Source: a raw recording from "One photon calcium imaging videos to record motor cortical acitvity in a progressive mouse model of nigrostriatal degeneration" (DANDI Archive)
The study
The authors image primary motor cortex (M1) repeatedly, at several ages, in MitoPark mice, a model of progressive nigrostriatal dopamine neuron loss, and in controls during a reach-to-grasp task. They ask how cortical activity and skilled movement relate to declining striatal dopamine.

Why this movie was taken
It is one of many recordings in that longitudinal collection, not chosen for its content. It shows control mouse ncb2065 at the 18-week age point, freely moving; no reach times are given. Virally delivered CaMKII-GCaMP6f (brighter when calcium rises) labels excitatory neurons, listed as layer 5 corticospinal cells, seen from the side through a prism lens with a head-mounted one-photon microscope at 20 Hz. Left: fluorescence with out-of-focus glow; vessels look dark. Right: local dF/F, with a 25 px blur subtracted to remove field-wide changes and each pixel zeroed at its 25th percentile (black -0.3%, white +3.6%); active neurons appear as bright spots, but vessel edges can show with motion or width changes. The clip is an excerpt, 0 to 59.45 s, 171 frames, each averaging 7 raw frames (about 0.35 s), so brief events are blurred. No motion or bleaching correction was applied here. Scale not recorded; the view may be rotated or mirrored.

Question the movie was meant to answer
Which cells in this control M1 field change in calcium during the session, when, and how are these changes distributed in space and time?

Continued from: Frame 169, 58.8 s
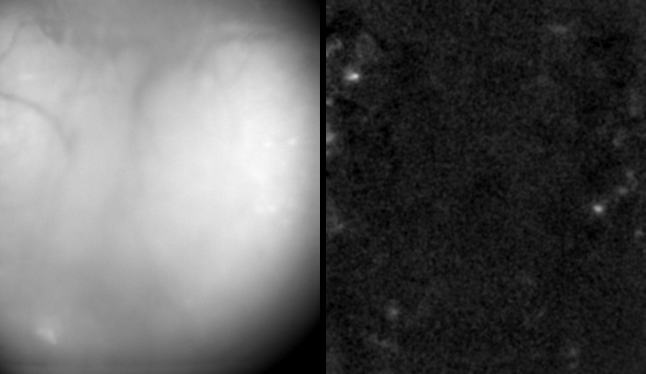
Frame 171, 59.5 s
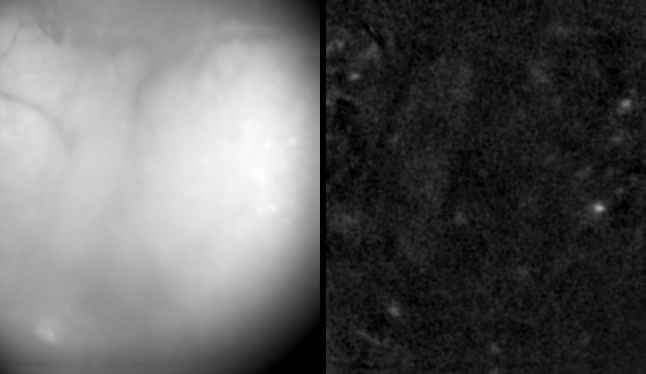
Excitatory activity is still changing hands when the clip ends. The upper vessel-side neuron loses about half its signal between 58.8 and 59.5 s, a fall that GCaMP6f clearance can account for, so its firing probably stopped or dropped sharply. A small source at the margin below it also fades. The far-margin cell, by contrast, stops declining and stays bright, which fits continued spiking, while the chain above it nearly disappears. This is another sign that these neighbours are separately driven. Higher on that side, a cell absent at 59.1 s is clear by 59.5 s, with a fainter one below. The low vessel-side cell persists weakly.

A broad, faint band emerges along the central vessel, and dark streaks appear at the upper vessel side. Slight motion or vessel-width change probably contributes, so the faint new central spots are uncertain.

Across the clip, sparse neurons are recruited repeatedly in small, partly overlapping groups, mostly near the two margins. Without reach times, these bouts cannot be tied to movement.

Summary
Excitatory neurons in this control motor cortex take turns firing in small, partly overlapping groups. Inputs drive spiking, calcium enters, and GCaMP6f brightens, then dims as calcium is cleared. A few far-side cells and one vessel-side margin source are active in the first seconds. Two neighbours among the large vessels switch on near 8 s; both are bright at 15.7 s, and one flares repeatedly until about 29 s, most strongly at 18.2 s. A far-side cluster is recruited stepwise from about 12 to 14 s, and activity is most widespread near 17-18 s. It falls near 23.5 s, then shifts toward the vessel side by 28.3 s. Several cells on both sides switch on near 29 s, before a deeper lull around 33.6 s. A vessel-side group recovers briefly at 35-38 s, activity sinks again near 41-42 s, and far-side cells dominate from about 43 to 48 s. One far-margin neuron, already prominent at 46.2 s, fires strongly from 52 s and remains active at 59.5 s. Many signals outlast clearance after one burst, so repeated spiking is likely. The shared input proposed for neighbours is inferred from timing.

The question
Partly answered. Scattered compact sources, probably neurons, change calcium throughout; about three quarters of the active area lies in narrow strips along the two margins. Another recording of this mouse shows a similar ring of active cells, whereas another control mouse shows them across the field, so labelling or focus probably shapes this layout. Onsets are usually staggered and membership changes: compare the far-side activity at 1.4 s, the vessel-side pair at 15.7 s, vessel-side dominance at 28.3 s, far-side activity at 46.2 s and the single strong far-margin cell at 59.5 s. No field-wide burst appears: blur subtraction would hide one, but the unsubtracted fluorescence varies by less than 2% and does not follow the number of active cells. Averaging limits onset timing, clipping hides peaks, and motion or vessel changes make the central glow uncertain. The stacked lower-margin signal behaves as one source with a reflection. Without reach times or a MitoPark comparison, the movie cannot link activity to movement or dopamine.

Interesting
1. The vessel-side neighbours switch between joint and separate activity: both are strong at 15.7 s, but only one near 28.3 s. Shared input plus cell-specific drive could explain this. I am fairly confident they are separate cells, less so about the input. Demixed, motion-corrected traces across sessions would test whether their coupling is stable; paired recordings could test for common input.

2. Three lulls, near 23.5, 33.6 and 41-42 s, end differently: the first two give way to the vessel-side group, including the same neuron, and the third mainly to far-side cells. They could mark behavioural pauses or changing arousal, but chance could contribute. Confidence is low. Aligning full-session, motion-corrected traces to video and pupil size, then comparing them with shuffled data, would test this.

3. A low vessel-side patch stays bright in fluorescence in all the frames shown, its contrast changing by only a few percent, with little matching dF/F. It may be a strongly expressing or unhealthy cell, or autofluorescence. A separate source close by brightens for about 20 s, far longer than other bouts at that margin. I am confident both are real, unsure what they are. Calcium-independent excitation and histology for indicator and nuclear filling could help.

